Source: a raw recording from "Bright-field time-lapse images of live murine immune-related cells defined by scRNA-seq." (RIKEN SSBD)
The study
Single live mouse cells were filmed in bright field, then isolated by an automated cell picker and profiled by single-cell RNA sequencing, which gave each cell its type. One set covers three cell lines (T cell, leukemia, hematopoietic progenitor), apparently imaged as a mixture (inferred from the file name); the other covers primary blood CD4+ T, CD8+ T and B cells.

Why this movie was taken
It is one of many single-cell recordings made to pair label-free images with a sequencing-defined type; it was not chosen for any event. This cell was assigned to the leukemia line. Greyscale transmitted light, Nikon Ti2-E, 20x objective, one focal plane; brightness is optical contrast and depends on focus, not a reporter. 30 frames, 1 min apart, 0 to 29 min. The field is a 32 x 32 µm crop, enlarged 4x to 0.08 µm per pixel, with fixed contrast. The crop appears re-centred on the cell in each frame (inferred), so travel across the dish cannot be read. No treatment or control is recorded; medium, temperature and substrate are unknown.

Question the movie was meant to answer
What do the shape, outline and internal texture of this cell look like over 29 min, and do they change?

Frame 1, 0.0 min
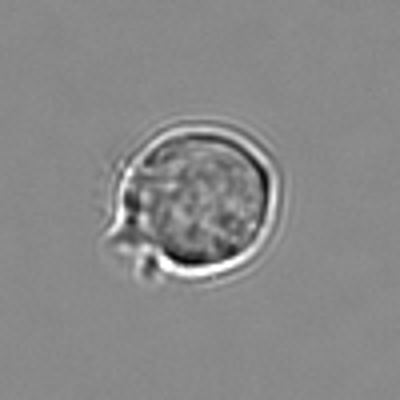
This leukemia cell is polarised: a smooth, nearly round body about 11 µm across carries an irregular projection on one side only. In blood-derived cells of this kind, a large nucleus usually fills most of the volume, leaving a thin rim of cytoplasm with mitochondria and vesicles. An actomyosin cortex under the membrane rounds the cell by tension, and where actin polymerises or the cortex weakens or detaches, the surface pushes out as ruffles, pseudopods or blebs.

Over most of its circumference the cortex appears evenly taut, giving a continuous smooth edge, and the membrane there seems intact. At the projection, the outline is drawn into a short point with a small knob beside it, and dark patches crowd the adjacent margin; they could be granules in the cytoplasm or folds of surface membrane. This could be a uropod-like rear gathering organelles, an active protrusion, or a bleb; debris stuck to the cell is also possible for the knob. One frame cannot give a direction of movement. The mottled interior probably combines nuclear chromatin and overlying organelles, but no nuclear boundary is certain, and contrast depends on focus.

With no stimulus recorded, the movie asks whether this asymmetry persists, remodels or retracts over 29 min, and whether the interior reorganises with it.

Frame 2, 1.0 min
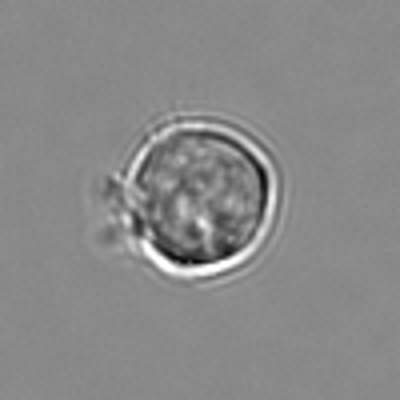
The cell is rebuilding its projection within a single minute while the rest of its surface stays taut. The drawn-out point has gone and the knob is no longer where it was. In their place, the same flank carries a cluster of small, faint lobes, centred slightly further round the cell. The body has rounded up beneath them, which suggests that the cortex pulled the broad base of the projection back in while new protrusions formed. Turnover this fast fits actin-driven ruffles or small blebs better than a stable uropod, and makes passive debris a weaker explanation for the whole structure. A slight roll of the cell could also have moved the knob or taken it out of focus.

The dark patches that lined this flank are reduced to one at the base of the lobes. If they were organelles, these probably shifted as the cytoplasm was drawn back; if they were surface folds, they flattened or moved outward with the new lobes. A new bright streak deeper in the cell could be a moving organelle or a fold, or a change in focus.

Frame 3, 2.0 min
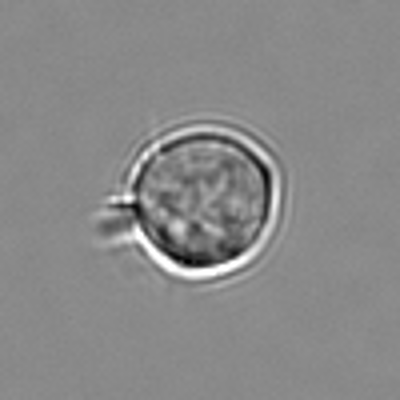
The cell has kept its protrusive site but gathered it into a narrower, straighter form, so the asymmetry persists while its shape turns over each minute. The scattered lobes have given way to a thin, sharp process and a broader, blurred one beside it. Both reach about 2-3 µm outward from the same flank, and together they occupy roughly 4 µm of the margin instead of 6 µm. Straight sides fit actin-supported spikes, or a folded ruffle partly out of focus, better than rounded blebs. The two could also be edges of one thin sheet.

Beside them the body margin is now smooth, and the dark patch at the base of the lobes has gone, so the cortex has probably closed up around a smaller base. Inside, the long bright streak is no longer there, and a bright spot and shorter streak lie nearer the protruding flank. Organelle movement, a slight roll of the cell or a focus shift could each explain this.

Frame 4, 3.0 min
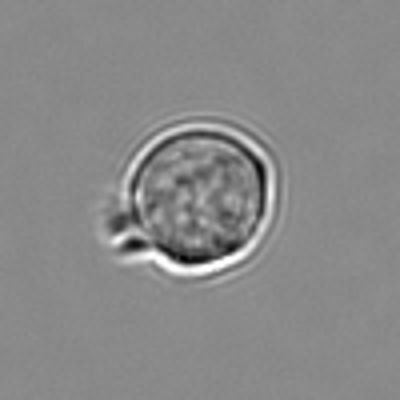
The cell has moved its protrusive site about 2 µm round the margin while its body holds its shape. The thin straight process has gone, and the cortex has a smooth edge where it stood. The same flank, further round, now bears a stubby, dark-cored lobe about 3 µm long with a fainter, out-of-focus lobe beside it. The blunt corner on the opposite side and the mottling of the far half have turned the same way by only about 4°, or roughly 0.4 µm at the margin. Whole-cell turning therefore contributes, but explains only a small part of the shift; a tilt is also possible.

Actin probably disassembled in one part of the protrusive zone and assembled in the next, as in a travelling ruffle. The stubby lobe may also be the blurred process from a minute ago, swung round and brought into focus. Either way, the straight spikes were short-lived, which favours a flexible, folded ruffle.

Inside, the bright spot and streak near this flank have given way to finer mottling, so organelles have moved or left focus; no net transport can be followed.

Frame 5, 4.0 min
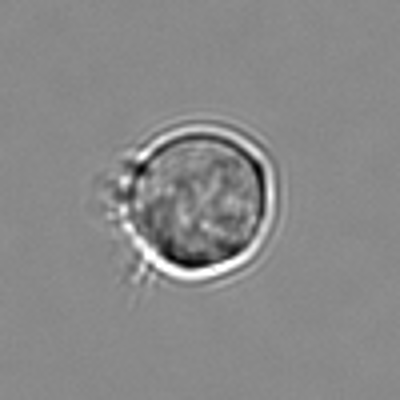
The cell has dismantled its single large lobe and spread its protrusive activity along about 10 µm of the same flank. The notch at the lobe's base has filled out into a straighter margin, so the cortex probably drew the lobe back and its cytoplasm rejoined the body. On one side of that site, small knobs, mostly about 1 µm across, now bead the edge; on the other, a few fine, faint hairs reach some 2-4 µm outward. The hairs fit thin actin-supported spikes or retraction fibres left by the withdrawing lobe, and the knobs fit small blebs or ruffle folds seen end-on.

Activity now lies on both sides of the old lobe, which weakens my travelling-ruffle reading: one broad, permissive flank seems to alternate between scattered and gathered protrusions. The far-half mottling and opposite corner turned by only a few degrees in this minute, so rotation of the cell cannot account for the spread.

Inside, the cytoplasm beside this flank has darkened in patches, perhaps from organelles returning with the lobe, or from altered thickness or focus.

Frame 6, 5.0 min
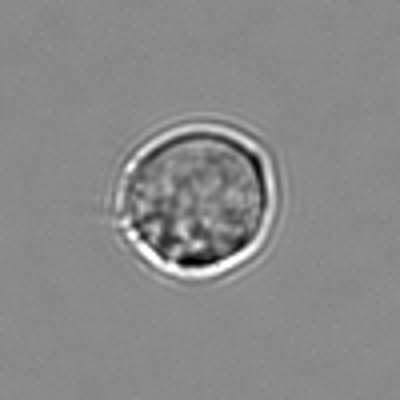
The cell has withdrawn nearly all its visible protrusions within a minute and is closer to a simple rounded body than at any earlier point. The fine hairs have gone, so those fibres were probably retracted or lost their actin support. Where knobs beaded the margin, a smooth, shallow bulge about 4 µm long now closes the outline. The cortex has probably pulled the small folds in while cytoplasm filled the region behind them; a low, broad bleb would look similar. The flank keeps some identity: two small knobs remain at one end of the bulge, with a very faint straight process reaching some 2 µm outward.

The whole cell also turned as it withdrew. The opposite corner and the far-half mottling moved together by about 8°, some 0.8 µm at the margin, and the far-half pattern is otherwise preserved. Near the flank, by contrast, the cytoplasm has become coarsely patchy beyond what this turn explains. Organelles may have been drawn in with the retracting protrusions. Alternatively, ruffles have shifted onto the cell's upper or lower face and are seen through the body, so protrusive activity may not really have stopped.

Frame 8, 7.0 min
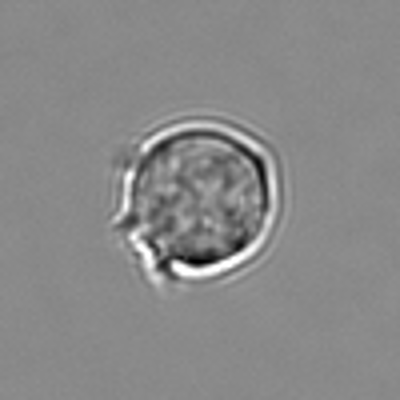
The cell has resumed protruding from the same flank, so the rounding at 5 min was a brief lull rather than a return to a quiescent sphere. The bulge was lost first: within a minute its margin narrowed to a blunt apex bearing fine spikes, with small beads further along. By 7 min these had reorganised into a short point about 1.5 µm long and, beside it, a ridge about 5 µm long whose blurred end stands some 2 µm off the body. The ridge looks like a membrane fold seen edge-on, supporting actin-driven ruffling; the bulge's rapid loss would also suit a retracting bleb.

Coarse patches beneath the flank shifted toward the apex, then faded to finer mottling as the ridge appeared at the rim. That favours folds on the cell's upper or lower face moving to the edge over lasting organelle transport, though a focus change could contribute. The opposite cortex and its corner remain stable, so the polarity persists.

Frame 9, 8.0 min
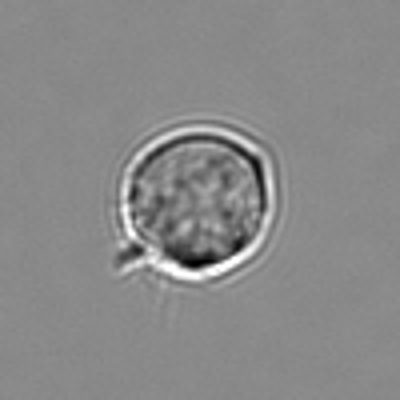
The cell has gathered its scattered protrusions into one stubby projection, about 3 µm long and 2 µm wide, while the cortex has closed smoothly over the rest of the active flank. The separate point and ridge are gone, and the new projection stands between their former sites, so the ridge probably folded outward or was drawn in as its membrane fed a new ruffle. Its dark core and narrow base recall the lobe at 3 min, which supports alternation between gathered and scattered protrusion on a permissive flank.

Two or three very faint hairs reach up to about 4 µm outward from near the ridge's former outer end. They could be retraction fibres left as it withdrew, though that would require adhesion to the substrate, or thin actin spikes newly in focus.

The branching texture in the centre and far half of the cell is largely recognisable from a minute ago, and the opposite corner persists. The remodelling is therefore probably local and peripheral, without a large roll or focus shift.

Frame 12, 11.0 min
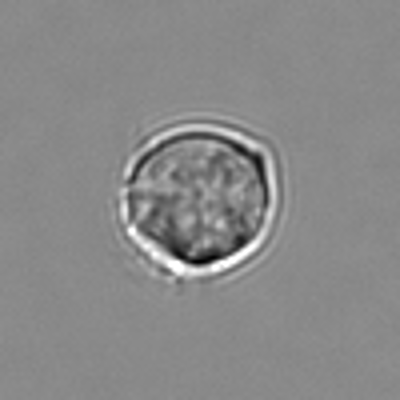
The cell completed another burst of protrusion on the same flank and then withdrew it. The stubby projection first broke up into small beads, while a thin dark line appeared across the margin a few micrometres away. A minute later, a cluster of folded lobes had spread some 4 µm outward from a base about 4 µm wide. By 11 min the lobes were gone and the cortex was closed again. The wrinkled outline of the lobes fits actin-driven ruffling better than rounded blebs.

The withdrawn flank is not evenly round: a straight edge about 5 µm long meets a short facet at a corner, with faint beads outside. Cortical contraction may have flattened it, although the edge of a ruffle lying over the cell could look similar.

The thin line at 9 min continued inward as a streak, and a similar streak lies near that site now. This suggests that remodelling has extended from the rim to folds on the upper or lower face. The body rocked by some 6-8° at 9 min and back by 10 min, with its far-half mottling intact, so the cell is free to turn slightly. The opposite corner became clearly sharper over the same minutes, perhaps because the cortex there kinked as the body was pulled.

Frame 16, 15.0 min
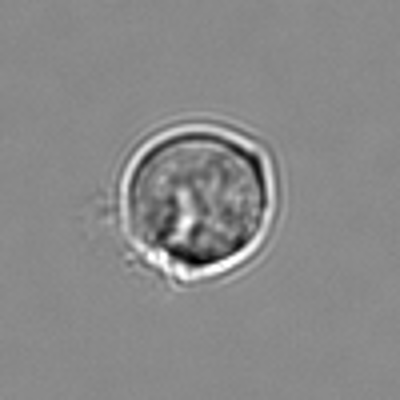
The cell has kept ruffling, but much of this activity now appears to lie over its upper or lower face. By 12 min the corner of the withdrawn flank put out a short spike, about 1-2 µm long, which was gone a minute later as the straight facet rounded out. The cortex then closed into an almost smooth outline at 14 min, while several parallel streaks crossed the body beneath the flank. By 15 min a bright streak about 4 µm long runs inward, and small lobes and a notch have reopened the margin where it points; faint hairs reach up to 3 µm outward further round.

Streaks replaced this fast fit membrane folds better than lasting organelles, though the bright spot seen at 13 and 14 min could be a vesicle. The far-side texture and corner change little, arguing against a general focus shift. A smooth outline therefore need not mean a pause, so my "brief lull" at 5 min was too confident.

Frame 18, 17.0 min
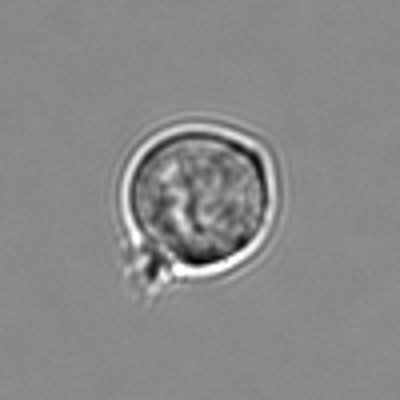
The cell has channelled its protrusive activity into one large, multi-lobed projection. At 16 min, the notched margin opened into a fan of straight, roughly parallel processes up to about 3 µm long, a pattern that fits actin-supported spikes or pleats in a membrane sheet. The adjoining cortex briefly lost its sharp dark rim and bulged slightly, perhaps because the edge there thinned, tilted or blebbed.

By 17 min that rim was crisp again, and the fan had gathered into a dark-cored cluster about 3 µm long on a base about 4 µm wide. A thin line now crosses this base, so the cortex may be tightening behind the projection, although an overlying fold could look similar.

Inside, the bright streak seen at 15 min vanished at 16 min, yet a winding one lies near the same site at 17 min. This recurrence weakens my preference for short-lived folds: a nuclear cleft or other lasting structure, intermittently obscured, is also plausible. The opposite corner persists, so the polarity holds.

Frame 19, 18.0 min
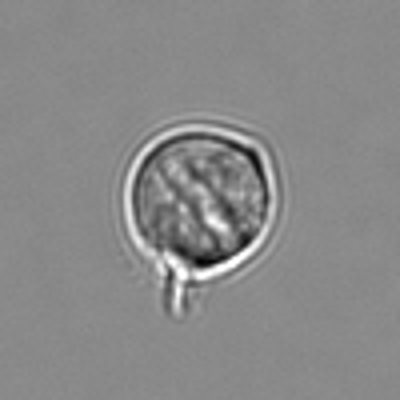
The cell has gathered its lobed cluster into a single straight process, about 3.5 µm long and 1-2 µm wide, on a much narrower base. A sharp, nearly straight edge now closes the body where a thin line crossed that base at 17 min, which supports the cortex having tightened behind the projection. The lobes probably folded together or were partly drawn in. The paired dark and bright lines suggest a membrane sheet seen edge-on, or a bundle of actin-supported spikes; a short tail is also possible.

Inside, the winding streak has been replaced by long, nearly parallel bands, some 5-8 µm long and about 2 µm apart, running roughly along the active flank rather than toward it. Ridges of membrane on the upper or lower face would look like this, and the rapid change again favours folds over a fixed nuclear cleft, though a tilt of the nucleus remains possible. The opposite corner persists, so polarity holds.

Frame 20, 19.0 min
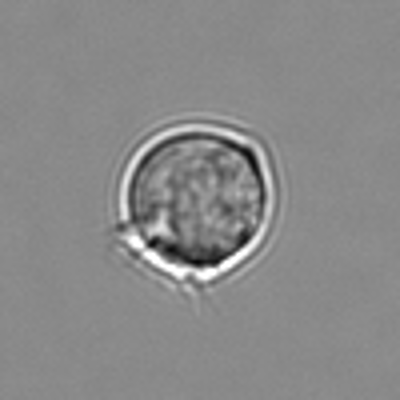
The cell has dismantled the straight process within a minute and replaced it with a flattened, almost straight margin about 7 µm long. Only small beads remain at its two ends, with faint hairs reaching about 2 µm outward at one of them, so a stable tail now looks unlikely. The cortex may have pulled the process in and tightened across its base. However, the margin is unusually high in contrast and broken into segments, which would also fit a membrane sheet that folded down along the body rather than being absorbed. The hairs could be retraction fibres or thin actin spikes.

Inside, the long parallel bands have dissolved into fine mottling, and a bright wedge now lies just behind one end of the flat margin. The far-half pattern that the bands had masked is back, largely as it was at 17 min but turned by about 5-7°. Its return supports transient surface folds laid over a lasting interior, and makes a fixed nuclear cleft or a lasting tilt of the nucleus less likely. The opposite corner has turned with that pattern, so this burst remodelled the active flank while the body behind it rotated slightly as one piece.

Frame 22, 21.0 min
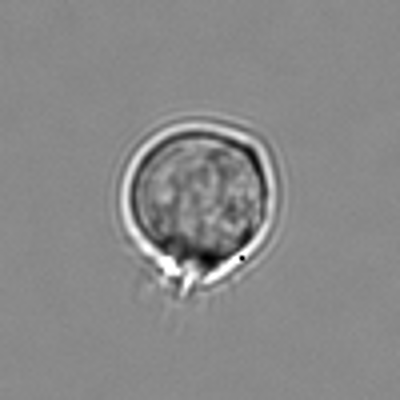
The cell has gone through another protrude-and-withdraw cycle, centred on the end of the flat margin that already bore hairs. By 20 min a pleated fringe about 5-6 µm wide had opened there and reached up to 4 µm outward, while the body behind it closed into a round, dark-rimmed edge. The other end of the flat margin, with its bead and inner wedge, became smooth. Such quick rounding makes the flat edge at 19 min more likely a folded-down membrane sheet than a tightened cortex.

By 21 min most of the fringe had been drawn in or folded back, leaving one short, straight process in a notch, between margins that now converge to a blunt point. Faint hairs fan about 4 µm outward roughly where the fringe stood, which suits retraction fibres, or actin spikes left after the sheet withdrew. Dark patches beside the notch may be returned cytoplasm or overlying folds.

A dark internal patch toward the far side and the opposite corner persist, so the cell probably did not roll much, and polarity holds.

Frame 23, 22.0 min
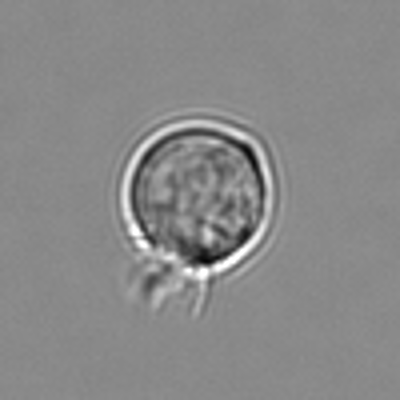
The cell has re-extended its active flank within a minute of withdrawing it, now as two separate protrusions. A blurred, pleated projection about 4 µm wide reaches some 3-4 µm outward, and a few micrometres away a straight, thin process extends about 3 µm. The pleats and soft contrast fit a thin ruffling membrane sheet partly out of focus; the straight process could be an actin-supported spike or a sheet edge seen end-on. Both stand where faint hairs fanned out at 21 min, so those hairs may have been edges of a sheet that never fully withdrew, which weakens my retraction-fibre reading.

The notch has closed and the blunt point has rounded, so the cortex probably relaxed to a rounder shape as membrane moved outward. Two small beads on the margin beside the sheet could be minor folds or blebs.

A bright spot flanked by short dark streaks has appeared behind the flank, probably an overlying fold or a vesicle. The far-side texture and opposite corner are largely unchanged, so polarity holds.

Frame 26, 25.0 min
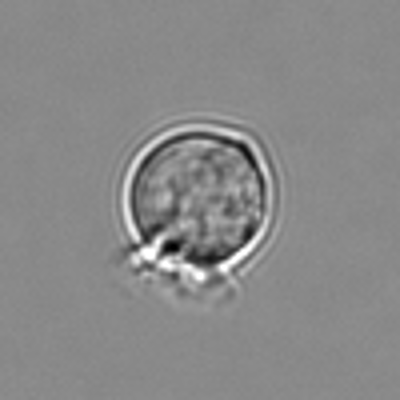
The cell has folded its compact projection back along the active flank while spreading a thin veil beyond it. By 23 min the pleated projection had sharpened into a knot of lobes and short spikes about 3-4 µm wide, set in an opening of the dark rim, and the separate straight process had gone. A minute later the knot had collapsed into a beaded, nearly straight margin, with a new short, straight process off its far end. By 25 min that process had given way to a faint, scalloped fringe about 6 µm wide, reaching up to 3 µm outward, which fits a ruffling membrane sheet partly out of focus.

A bright wedge beside a dark patch now cuts inward behind the margin, much as at 19 min. Membrane probably folded over the body there, though a cortical indentation or vesicle is possible. The earlier inner bright spot vanished by 23 min, favouring a transient fold. The opposite corner and far-side texture persist but have turned together by about 6° since 22 min, so the body rotated slightly as a unit while its flank remodelled.

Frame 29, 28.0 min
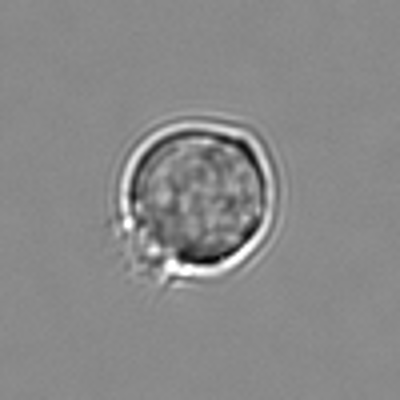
The cell has withdrawn one protrusive site and opened another further round the same active flank. By 26 min the folded margin had rounded up, leaving a small lobe and bead with faint hairs; a minute later the cortex had closed there behind one short, straight process. Meanwhile a small break appeared in the rim about 8 µm away. By 28 min the dark rim was interrupted over about 5 µm between these two sites, with beads along the gap and a faint fringe and hairs reaching some 2-3 µm outward.

The new site began apart from the old one, so activity probably shifted within a permissive region rather than travelling as one continuous ruffle. The gap could be a pleated sheet, a thinned edge or a weakened cortex; actin itself is not visible.

The inner wedge and dark patch vanished by 26 min, favouring a transient fold over a lasting vesicle or indentation. Deeper mottling stays partly recognisable, probably chromatin or stable organelles, and the opposite corner persists, so overall polarity holds.

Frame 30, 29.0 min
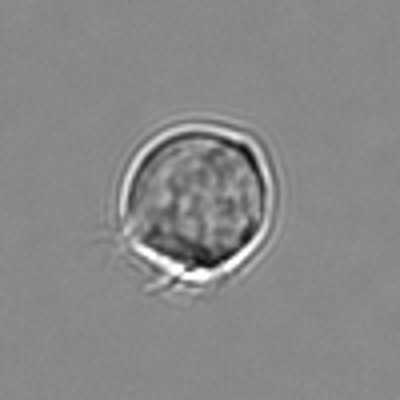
The cell has closed the 5 µm gap in its rim within a minute, replacing the beads with a continuous, nearly straight margin about 4-5 µm long. A process of about 2-3 µm still projects where this margin meets a blunt point, and faint hairs reach up to 3 µm outward at its other end. A dark band now runs inside the margin, roughly parallel to it. Together these suggest a pleated sheet that gathered and folded down against the body, much as at 19 and 25 min, although cortical contraction could also flatten the edge. Such quick closure makes lasting cortical damage an unlikely cause of the gap.

The far-side mottling and opposite corner remain recognisable, but both now lie about 23-26° further round than at the start, so the body has turned slowly as one piece. Over 29 min, then, the cell kept one protrusive flank that remodelled every minute or so, probably through actin-driven ruffling, while the rest of its cortex stayed mostly smooth. The flank crept round in the same direction, and by more than the body turned. Near-flank texture changed with it; no lasting organelle rearrangement, rounding or division is evident, and migration cannot be judged.

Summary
This leukemia cell behaves as a rounded body under apparently even cortical tension, with one flank where the surface repeatedly pushes out and is withdrawn or folded back. The body stayed about 11 µm across, varying by only about 2%. A point and knob at 0 min became beads and hairs by 4 min, then a nearly smooth outline at 5 min. Protrusions gathered again by 8 min, and streaks over the body at 14-15 min suggested folds on its upper or lower face. A fan and lobed cluster at 16-17 min became one process at 18 min, a flat margin at 19 min, and a fringe that had largely withdrawn by 21 min. The flank re-extended at 22 min; a rim gap at 28 min closed by 29 min.

Mixed spikes, veils and pleats fit actin-driven ruffling: linear ruffles elsewhere combine spike-like and veil-like parts, form within a minute and can fold back toward the cell centre (PMC11507850). Short lifetimes alone do not decide it, because blebs elsewhere expand in 10-30 s and retract over 1-2 min (PMC4632591), so blebs may contribute. The whole cell also turned slowly: corner and far-half mottling rotated together by about 23-26°, mainly in the first 5 min and after 17 min.

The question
The movie answers this partly. Shape and outline are clear: a round, smooth-edged cell keeps one irregular flank that changes between nearly all frames, while most of the rest stays smooth (0, 4, 15, 21 and 29 min). The opposite corner sharpens to a peak near 11 min, then partly softens but stays distinct to 29 min. Internal texture has two parts. The far-half mottling is the same pattern from start to end once the rotation is allowed for, so it is a lasting structure of the cell. Streaks, bands and wedges near the active flank come and go (15, 18, 19 and 25 min), and at 18 min bands briefly mask the far-half pattern, which returns a minute later. One label-free focal plane cannot identify the lasting structure as chromatin or organelles, nor fully separate surface folds from focus changes. One-minute sampling also misses how protrusions form, and migration cannot be read from a re-centred crop. Three other recorded cells of this line ranged from almost smooth to strongly deforming, so this ruffled flank need not be typical.

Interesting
1. The body turns, and the protrusive flank moves further than the body does. Between the first and last ten minutes the flank's centre shifted about 45° round the cell, some 27° (nearly 3 µm of margin) beyond the turn of the interior. Polarity is thus persistent but not rigidly fixed to the body. Confidence is high for the rotation and moderate for the extra drift; whether ruffling drives the turning is a guess. Uncropped imaging with membrane and nuclear labels would test it.

2. The corner opposite the ruffling flank sharpens, persists and turns with the interior, so it appears to belong to the cell body. It could mark a cortical kink, a nucleus pressing on the membrane, or an adhesion that moved as the cell turned. I am confident that it persists, but not of the cause; labelled myosin, a nuclear dye and interference reflection imaging would distinguish these.

3. The flank alternates between spread fringes and flattened margins with inner streaks (19, 25 and 29 min). Membrane may fold over the body rather than being fully retracted. Confidence is moderate; fast three-dimensional imaging of membrane and F-actin, with Arp2/3 or myosin inhibition, could separate folding, retraction and blebbing.

